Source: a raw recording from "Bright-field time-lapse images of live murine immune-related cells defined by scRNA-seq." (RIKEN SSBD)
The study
The depositors filmed single live mouse cells, then isolated each with an automated cell picker and assigned its type by single-cell RNA sequencing. One set covers three cell lines (T cell, leukemia, hematopoietic progenitor); the other covers primary blood CD4+ T, CD8+ T and B cells.

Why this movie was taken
It is one of many recordings in a collection pairing label-free movies with sequencing-defined cell types, and was not chosen for a particular event. It shows one cell of the leukemia line, imaged in a mixture of the three lines (inferred from the file name). No treatment, stimulus or control is recorded; medium, temperature and substrate are unknown. Single-panel greyscale bright field, one focal plane, Nikon Ti2-E, 20x objective; brightness is optical contrast and depends on focus, not a reporter. 30 frames, 1 min apart, 0 to 29 min. The field is 32 x 32 µm, enlarged fourfold to 0.08 µm per pixel with fixed contrast, so fine detail is limited. The crop appears re-centred on the cell in each frame (inferred), so travel across the dish cannot be read.

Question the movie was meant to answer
What do the shape, outline and internal texture of this live cell look like over 29 min, and do they change?

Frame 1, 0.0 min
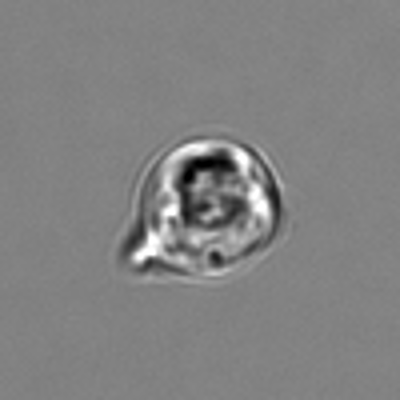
This is a single mouse leukemia cell, a transformed blood cell that normally grows loose or weakly attached. An actin-myosin cortex under its membrane holds such a cell round by tension; where that cortex is weakened, or where actin polymerises against the membrane, the surface can push out as a bleb or pseudopod, and myosin contraction can pull a rear tail (uropod) in. Inside, a large nucleus usually leaves only a thin shell of cytoplasm carrying mitochondria, vesicles and lipid droplets. With no stimulus recorded, the movie probes the cell's spontaneous shape and internal rearrangement over half an hour.

At the start the cell is asymmetric: a rounded body about 11 µm across is drawn out at one corner into a blunt, tapering protrusion 2-3 µm long. It could be a uropod, a pseudopod or a point of adhesion; one frame cannot tell, and re-centring hides any travel. The continuous, smooth outline elsewhere suggests an intact membrane under tension. A mottled region 5-6 µm across, with a very dark edge, lies inside the body. It could be the nucleus, but its dark edge set against a bright border is the reverse of the cell's own outer rim, so it may instead be a thick part of the cell standing at another height, seen end-on. Grainy cytoplasm surrounds it, and a compact dark body, perhaps a vesicle or lipid droplet, lies near the membrane on the protrusion's side of the cell.

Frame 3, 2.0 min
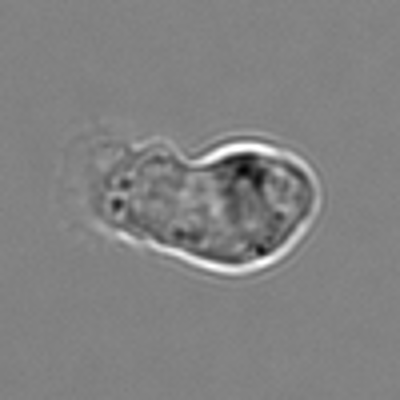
Within two minutes the cell abandons its rounded form and polarises, stretching to about 18 µm long. By 1 min a thin, granular lobe has spread from the side where the blunt protrusion sat, while a smooth, pale bulge swells from the opposite end. By 2 min the lobe has broadened and merged with the body across a one-sided waist, and a faint veil fringes its far end.

The veil looks like a thin, actin-driven lamella spreading on the substrate, with cytoplasm following into the lobe, where small dark granules now lie. The opposite bulge was probably a bleb, pushed out by cortical pressure and then absorbed into the body outline. The earlier protrusion now seems more likely a nascent pseudopod than a uropod, although the cell may also have turned.

At 1 min the bright border of the dark ring runs straight on into the cell's outer edge on one flank, so the ring looks more like the steep side of a thick, raised part of the cell than a nuclear envelope. By 2 min it has faded to a dark arc toward the end away from the veil, as if that thick part were leaning over or flattening; the nucleus itself cannot be placed. The mostly continuous outline argues against fragmentation.

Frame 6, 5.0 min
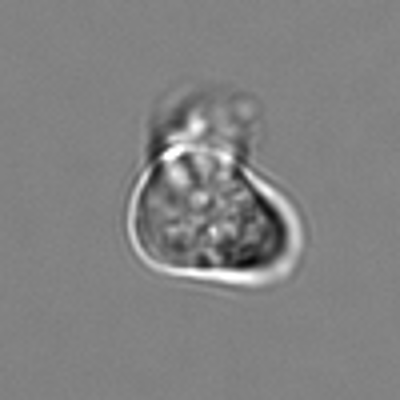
The cell pulls its first front back and then protrudes somewhere else, while its thick opposite end stays put: here the fronts are short-lived and the rear lasts. By 3 min the broad veil has shrunk to a small fringe, while a notch and transverse band divide a flatter granular part from a rounded, dark-edged end. This end lies on the side to which the dark arc had shifted at 2 min, so the earlier ring may have been the same thick pole seen from above. By 4 min the main body has shortened from about 19 to 14 µm, and the granular part has swollen into a smooth dome. Probably myosin tension gathered the body while pressure drove cytoplasm forward. The band might be a constriction of the cortex or a fold.

A faint lobe extends opposite the dark-edged end at 4 min; by 5 min a blurred, ruffled cap about 8 µm wide occupies a different flank. The dark-edged end keeps roughly its place, which favours a new protrusion over whole-cell rotation, although one-minute gaps cannot exclude turning. The blur puts the cap outside the focal plane, perhaps as actin-rich ruffles or blebs, so the earlier veil may not have been firmly attached either. The sharply bounded main body gives no sign of lysis.

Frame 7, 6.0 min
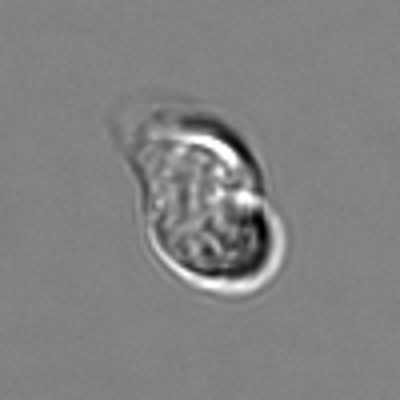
The cell polarises again along the axis set by the 5 min cap, which now looks more like the start of a new front than passing ruffles or blebs. Within a minute the body narrows to about 9-10 µm and lengthens to about 15 µm. Granular cytoplasm fills the front half, and a faint veil extends 2-3 µm beyond it, skewed to one side. Probably actin polymerisation spreads the veil while cortical contraction at the rounded, dark-edged rear pushes cytoplasm forward, although one-minute gaps could also hide the cap retracting and the cell turning.

A sharp notch indents one flank between front and rear, recalling the one-sided waist at 2 min. It may be a local band of actomyosin or a fold where the front bends. The front's edge contrast is the reverse of the rear's, so the two halves probably lie at different heights. The nucleus cannot be placed confidently in the mottled interior.

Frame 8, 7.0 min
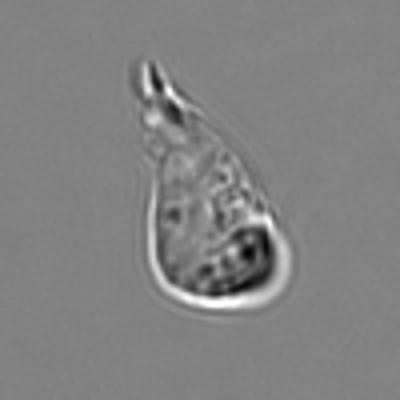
The cell stretches further along the 6 min axis, from about 15 to 20-21 µm, but its leading end narrows instead of spreading. The faint veil is gone, and in its place the body tapers into a high-contrast tip about 5 µm long and 1-2.5 µm wide. Probably the thin sheet folded or contracted into a thicker strand, perhaps held at its end by adhesion while the body pulled away. It could also be a narrow pseudopod. If it is a tether or uropod, the end I called the front at 6 min is now the rear; re-centring hides the direction of travel.

The flank notch has opened out, leaving an edge where a compact, dark, granule-rich pocket meets the paler body. Organelles may be crowded there, although greater thickness would also darken it. The smoother area beside it, with one dark spot, could be the nucleus with a nucleolus, now flatter or better focused, but this is uncertain.

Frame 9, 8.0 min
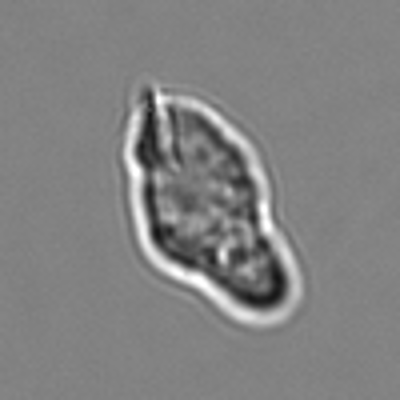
The cell redistributes its volume rather than lengthening: it stays about 20 µm long but fills out beside the tapered tip and pushes a rounded lobe from the opposite end. The strand that stood clear at 7 min now lies as a narrow crease along a smooth dome of cytoplasm, with only about 1 µm projecting. Probably cortical contraction pulled the strand in while pressure swelled the neighbouring membrane; a sheet folding over the body could look similar.

At the other end, the broad, dark-edged base narrows into a lobe about 5 µm wide behind a shallow two-sided waist. A new pseudopod there would favour the tip being the rear, but a squeezed-out rear could look the same. Paler, grainy cytoplasm replaces the dark pocket, which weakens the case for stable organelle crowding. My possible nucleus is no longer distinguishable. The even rim suggests steeper edges all round, though a focus shift could contribute, and the intact outline argues against lysis.

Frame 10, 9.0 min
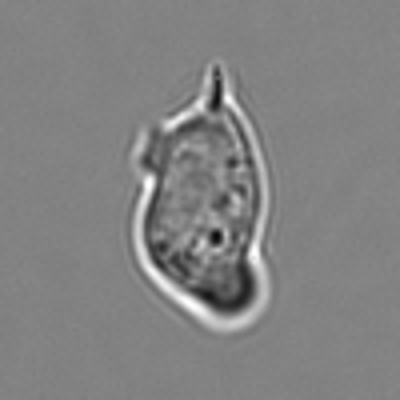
The cell draws in its broad lobe and again carries a thin spike at the opposite end, so the strand's withdrawal at 8 min was brief or only apparent. The spike stands about 3.5 µm clear and 1 µm wide, close to the 7 min tip. It could be the same strand pulled free as the body shifted, perhaps a retraction fibre or narrow tail held by adhesion, or a new actin-supported projection. A small, blurred flap on the neighbouring flank, near the old crease, may be leftover folded membrane or a new ruffle.

The lobe is shorter and its two-sided waist is now a notch on one flank, which weakens the case for a steadily advancing pseudopod; cortical tension probably returned cytoplasm to the body.

Inside, granules lie along one flank and toward the lobe around a smoother region, possibly the nucleus displacing organelles. A sharp, dark body about 1 µm across may be a lipid droplet or vesicle brought into focus, not necessarily newly formed.

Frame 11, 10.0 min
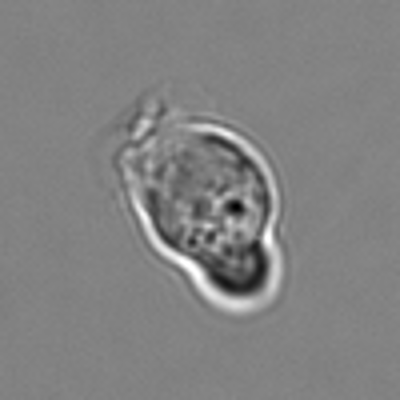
The cell spreads a thin front again on the side where the blurred flap sat at 9 min, so that flap was more likely a new ruffle than leftover membrane. A very faint veil about 9 µm wide now fringes that end, with a bright, crumpled fold standing on it; actin polymerisation probably extends the sheet while part of it lifts or buckles. The spike is gone, either retracted or folded into this sheet, which argues against a lasting tether.

At the opposite end the lobe is again set off by a two-sided waist, about 6 µm across and strongly dark-edged. This veil-and-knob layout repeats that at 6 min, so the lobe now looks more like a contracted, uropod-like rear than the pseudopod I considered at 8 min, although travel remains hidden.

The dark body persists near the same flank, supporting a discrete vesicle or droplet. Granules cluster toward the waist, perhaps gathered behind the nucleus, whose border I cannot resolve.

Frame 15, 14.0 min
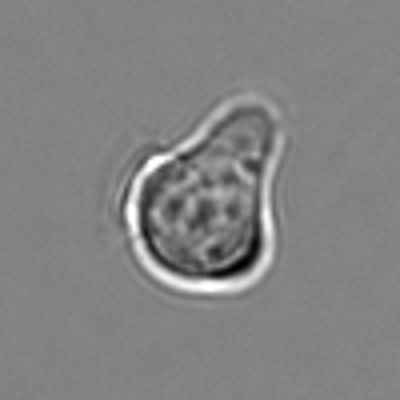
The cell holds the axis it has had since about 6 min until 13 min, then gathers itself within one minute. At 11 min ruffles crumple at the front; by 12 min granular cytoplasm has filled the narrowing region behind a small veil, and by 13 min the cell is about 21-22 µm long with a ruffled tip. The knob persists opposite until 12 min, then merges into a tapered corner. This supports the uropod-like rear and fits the view that the rear outlasts individual fronts.

By 14 min the cell has shortened to about 16-17 µm, its corner absorbed into a round body about 10-11 µm across. A smooth lobe about 5 µm wide replaces the ruffles, probably filled by contraction-driven flow and resembling a bleb-like pseudopod, although turning could contribute. A faint fringe on one flank may be another thin sheet.

Two sharp dark bodies are in view at 11 min, one central and one against a flank. The one lying on the membrane at 12 min is closer to the second, so it need not be the droplet or vesicle seen at 9-10 min, and neither can be followed afterwards. A curved inner line beside the dark rear crescent may be the nuclear margin or a cortical fold.

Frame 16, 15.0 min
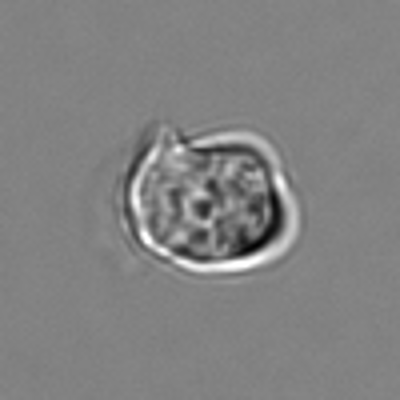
The cell gives up its lobe and draws itself into a compact body, about 13-14 by 10-11 µm, completing the gathering begun at 14 min. The lobe has sunk into a broad shoulder, so probably cortical contraction returned its cytoplasm; that fits a bleb-like pseudopod that never became a lasting front, although tilting out of the focal plane could also shorten it.

A small pointed spike, 1.5-2 µm long, now stands where that shoulder meets the neighbouring flank. It may be membrane pinched up during retraction, or a ruffle seen edge-on. The flank beside it has reversed edge contrast and carries a very faint fringe, where the fringe lay at 14 min, so a thin sheet may be starting a new front there. The dark crescent has moved partway round the body to face this flank, which suggests that the axis reoriented or the cell turned.

A compact dark spot about 1-1.5 µm wide sits centrally, possibly a nucleolus, vesicle or droplet; the nuclear border remains unresolved.

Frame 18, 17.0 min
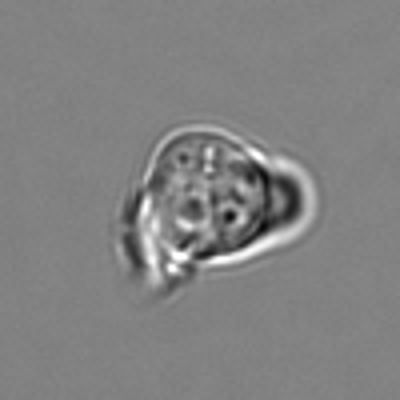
The cell relocates its ruffling front while keeping a rounded knob, so its poles do not move together. At 16 min a crumpled cap about 9 µm wide covers the flank where the 15 min spike stood, making that spike more likely an early ruffle than membrane pinched up by retraction. By 17 min a smooth dome has replaced the cap, and folds about 8 µm long stand on another flank, roughly opposite the knob. Probably actin protrusion collapsed at one site and restarted at another, although rolling about the knob's axis could carry one ruffle round.

The knob grows from the dark crescent's side to about 3 µm beyond the round body, with only a shallow dip on each side of its base. Because it forms where the dark-edged rear already lay, a contracted, uropod-like rear is more likely than a newly placed bleb, although pressure may still help to fill it. Its wider, softer rim puts it at a different height from the rest of the body. A curved line separates it from the round, mottled body and could be the nuclear margin or the cortex at the neck. A sharp dark body about 1 µm across lies near that line, probably a droplet or vesicle; a larger, fainter spot may be a nucleolus.

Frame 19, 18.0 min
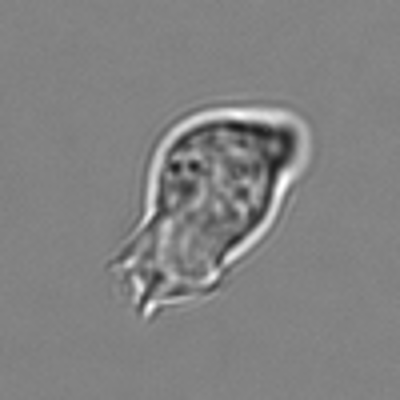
The cell settles its axis for now: the folds opposite the knob at 17 min have become a full leading edge, and the cell lengthens from about 16 to 19-20 µm. The front is about 8-9 µm wide and ends in two pointed corners joined by thin, crumpled membrane. Probably actin ribs or folds hold the corners out while the sheet between them lags, although adhesions could pin them as the membrane pulls back. Behind it, a smoother zone with few dark granules suggests that cytoplasm has filled the base while larger organelles stay in the body.

The knob shortens into a broad, dark-edged corner as its neck widens, probably because cortical constriction there relaxed. The curved line across the neck is no longer distinct, which weakly favours cortex over nuclear margin.

Two sharp dark bodies, each about 1 µm across, now lie beside one flank. They may be droplets or vesicles; I cannot match either securely to the 17 min body.

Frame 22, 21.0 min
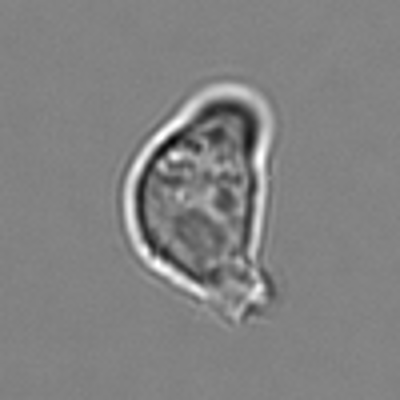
The cell keeps its rear in place while its front shrinks and shifts sides, so the axis now outlasts the leading edge. By 19 min the wide front has drawn back to a faint veil about 4 µm across, while a smooth dome swells from the neighbouring flank, cut off from the knob by a sharp notch. By 20 min the notch has opened and the dome has joined a rounded body. Probably cortical pressure pushed the dome out, and the local constriction then relaxed.

By 21 min a crumpled ruffle occupies the other side of the front end, and the convex flank has switched sides too. This near mirror image could mean rolling about the long axis as readily as a newly built ruffle.

Granules now crowd toward the tapered rear, leaving a smoother front half with a faint oval about 4 µm wide, possibly nucleus. Migrating lymphocytes often carry the nucleus ahead of their organelles, so the smooth zone I called cytoplasm at 18 min may have included it.

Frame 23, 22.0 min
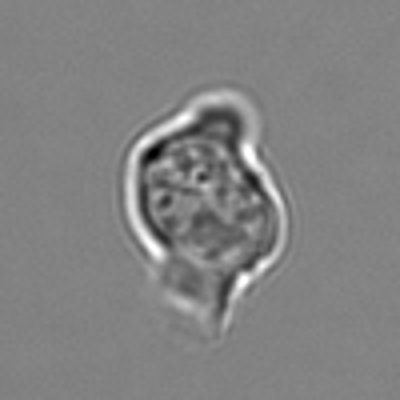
The cell keeps its axis and length of about 19 µm but divides more sharply into a front, round body and rear knob, much as at 17 min. A neck has formed again behind the granular body, setting off a knob about 5 µm wide and 3-4 µm long. Probably a cortical actomyosin constriction tightened there. The knob shows few granules, but its wide, soft rim puts it away from the height of the body, where blur would hide small organelles. It could be a pressure-filled swelling or a raised, uropod-like rear; its return at the same pole favours a lasting rear structure.

At the front, a smooth wedge about 6 µm long replaces the crumpled ruffle, with a faint veil on one side and a sharp, straight edge on the other. Actin probably respread the sheet, although a fold tilting flat would look similar. The formerly straight flank now bulges, so some rolling remains possible.

Granules remain denser in the rear half of the body, as at 21 min, with some spread along the flanks. The faint oval has given way to an irregular dark patch, leaving the nucleus unplaced; curved lines at both ends could bound the nucleus or simply the thicker body.

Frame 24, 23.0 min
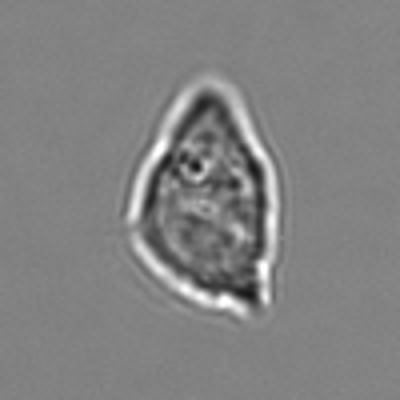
The cell relaxes its rear constriction and draws its thin front back, giving up the three-part layout within a minute while keeping its axis and a length of about 19 µm. The neck opens and the knob merges with the body into a smooth cone. This repeats the change from 17 to 18 min, so probably cortical actomyosin there tightens and lets go over minutes, exchanging cytoplasm between knob and body.

At the front, the wedge and veil have gone. A smooth, convex margin crosses the end obliquely to a crumpled, pointed corner, probably the remains of the sheet folded or pulled in as cytoplasm filled its base; rolling could also hide it. A curved line 1-2 µm inside this margin may bound the nucleus or the thicker body.

The sharp dark body at the base of the cone is probably the one seen near the neck at 22 min, likely a droplet or vesicle. Smaller granules gather beside it while the front half stays smoother, so the rearward crowding of granules persists as the neck opens and closes.

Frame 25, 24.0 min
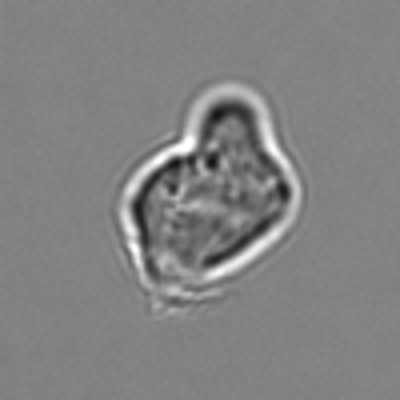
The cell tightens its rear neck again and moves its ruffling front to the other side of the same end. The cone at 23 min has become a knob about 5-6 µm wide and 4-5 µm long, while the body behind it widens from about 12 to 14 µm. Knobs at 17, 22 and now 24 min suggest repeated but irregular cortical contraction at the neck. The knob again shows few granules, which would suit pressure-driven cytoplasm, but it lies at another height, where granules blur. Its repeated return at the dark-edged rear fits a uropod-like pole better than a series of unrelated blebs.

At the front, the pointed corner has gone, and thin, crumpled membrane about 6 µm wide fringes the opposite flank's end. The smooth oblique margin has switched sides too, as at 21 min. This time the sharp dark body stays on the same side of the neck, so if it is one droplet or vesicle, a simple half-roll is less likely and local retraction with new actin-driven ruffling more likely. Other granules still lie mostly rearward; the nuclear border remains unresolved.

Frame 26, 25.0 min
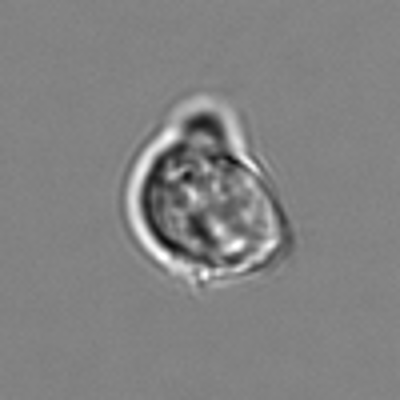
The cell gathers itself into a more compact form and shifts thin membrane to another flank, keeping its rear knob. It shortens from about 18-19 to 15-16 µm as the angular body becomes round, and the knob narrows to about 4 µm. Probably cortical tension is pulling in the front while the neck stays constricted, returning some cytoplasm from knob to body; tilting of the knob, now blurred, would also make it look smaller.

The front ruffles have dwindled to a bright nub about 1 µm across. From there a low margin with reversed edge contrast runs around the flank that was smooth and steep at 24 min, widening to a faint flap at its corner. This is probably an actin-driven sheet starting there, although rolling could have exposed it.

The sharp dark body, if the same one, remains on its side of the neck but lies deeper in the body, again weakening a simple half-roll. Coarse bright and dark patches near the front may be folds or the thickened body, so the nucleus remains unplaced.

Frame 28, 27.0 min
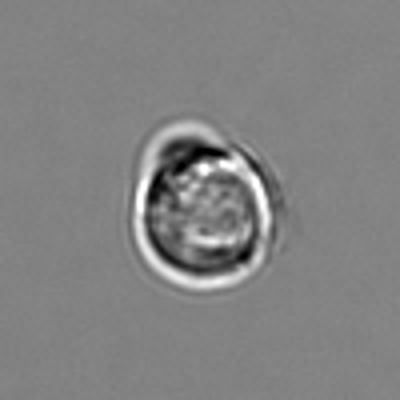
The cell finishes gathering itself: it takes back most of its rear knob and moves its thin front round to the flank where the 25 min flap began. By 26 min the old front nub is gone and that end is smoothly rounded, while the flank is drawn to a blunt point with a wisp of veil. Bands inside converge on this point, probably membrane folds or ridges pulled toward it.

By 27 min the point has sunk into a round flank fringed by a faint veil about 9 µm long, so an actin-driven sheet there now looks more likely, although turning remains possible. The knob survived to 26 min, then fell to a low cap, shortening the cell to about 13 by 11 µm. Cortical tension probably returned its cytoplasm as the neck widened, much like the gathering at 15 min.

Bright granules lie between the cap and a rounded, finely mottled area about 5 µm wide. This may be the nucleus with organelles behind it, but a fold could form its curved edge. The sharp dark body can no longer be followed.

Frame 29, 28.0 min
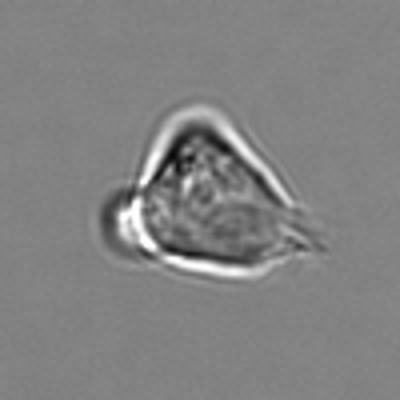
The cell ends its brief gathering by polarising along a new axis, lengthening from about 13 to 18-19 µm within a minute. The flank that carried the faint veil at 27 min is now drawn into a tapered end with crumpled, pointed membrane about 3 µm long. This supports an actin-driven front there, with the folds perhaps marking sheet that buckled or was held at its tip by adhesion.

The old rear cap has merged into a smooth, blunt corner at the side of the new axis, so that pole probably lost its constriction. Opposite the new front, a blurred lobe about 6 µm wide emerges from behind a sharp body edge. Its reversed contrast puts it at another height; it may be a pressure-driven bleb or a new rear knob, but an out-of-focus ruffle or turning remains possible.

Dark granules cluster near the old rear, while a smoother oval about 4-5 µm wide lies toward the front. It may be the nucleus, though the curved lines around it could be folds.

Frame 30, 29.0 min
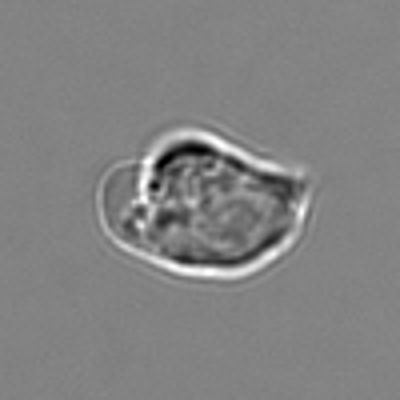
The cell withdraws its newest front and fills the lobe at the opposite end, so the polarity seen at 28 min has already weakened. The crumpled tip has shrunk to a blunt, slightly concave margin, while the lobe, about 6.5 µm wide and 4 µm long, is now smooth, sharp-rimmed and mostly clear. This favours a pressure-driven bleb over the ruffle or rear knob I considered, although its sharper rim may partly reflect a focus shift. The old body edge still crosses half its base, perhaps as remaining cortex, but the other half looks open, with granules lying within it. Probably cytoplasm is entering there, and the lobe could become a pseudopod or be pulled back.

A finely mottled oval about 5-6 µm wide persists near the withdrawn front, making a nucleus somewhat more likely. A sharp dark body, probably a droplet or vesicle, sits at the lobe's base.

The movie ends with the outline intact and shape still changing: repeated, short-lived protrusion and contraction, with no sign of lysis or division.

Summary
This leukemia cell repeatedly extends and withdraws its front and gathers itself, with no recorded stimulus, while one thick, dark-edged pole persists. Probably actin polymerisation extends thin, ruffling sheets, while actomyosin tension squeezes cytoplasm between body, front and knob and pushes out smooth blebs; none of these molecules is labelled. From a rounded body with one blunt protrusion (0 min), it spread to about 18 µm by 2 min, shortened by 4 min, and stretched to 20-21 µm with a narrow tip at 7 min. A veil-and-knob layout held from about 10 to 12 min, and the cell reached 21-22 µm at 13 min before becoming compact by 15 min. The dark-edged rear can be followed from 3 to 26 min, less surely while the cell was compact (14-15 min), and swung round gradually with its largest step at 17-18 min. Its neck was narrow at 17, 22 and 24-26 min, weakly one-sided at 18 min and absent at 23 min. The cell gathered again to about 13 by 11 µm at 27 min, polarised along a new axis at 28 min, then withdrew that front as a clear lobe filled opposite (29 min). Rolling may explain some changes.

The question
The movie answers it clearly for shape and outline, but only partly for internal texture. Shape changes nearly every minute: compact with a corner (0 min), elongated with a strand and lobe (8 min), round with a knob and folds (17 min), conical (23 min), and oval with a clear lobe (29 min). The outline stays continuous but alternates between smooth domes, crumpled ruffles, faint veils and notches. Inside, granules lie mostly toward the rear whenever the cell is clearly elongated with a sheet at its front (9-11, 18-23 min), and this bias disappears when it gathers (14-17, 25 min). The smoother front zone may hold the nucleus; a mottled oval at 27-29 min is only a probable nucleus, and the dark ring at 0-1 min may be the thick pole seen end-on. Focus, thickness and possible rolling limit the texture reading, and re-centring hides travel. One cell cannot define the line: of three other leukemia cells in the collection, one shows a similar lasting dark-edged rear and knob, one stays mostly round with small ruffles and lobes, and one barely changes.

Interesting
1. The rear neck narrows and widens within minutes (17-26 min). This could be pulsed cortical contraction exchanging cytoplasm with the knob. Migrating T cells in a 3D matrix alternate rear retraction and forward extension about every 100 s [PMC9090490], too fast for one-minute frames to follow. Confidence is moderate for the shape change, low for mechanism. Faster 3D imaging of a myosin reporter, with and without ROCK or myosin inhibition, would test it.

2. The cell makes both thin, crumpled sheets (10, 18 min) and smooth lobes (14, 29 min); the last lobe is mostly clear, with a body edge across part of its base. It may switch between actin-driven and pressure-driven protrusion; in T cells, lowering Arp3 replaces lamellipodia with blebs [PMC7028084]. Confidence is moderate. Membrane and F-actin imaging could show whether cortex initially lags behind the lobes; Arp2/3 and myosin inhibitors should affect the two types differently.

3. The rear pole outlasts every front from 3 to 26 min. Its wider, softer rim suggests that it sits at a different height from the body, perhaps as a raised, uropod-like rear; in migrating T cells a smooth, stationary region likewise marks the rear [PMC9090490]. A stable rear may therefore hold polarity while fronts come and go. Confidence is moderate for the persistence, low for uropod identity. Uncropped volumetric imaging with nuclear, centrosome and uropod markers would test this and show whether the cell migrates.

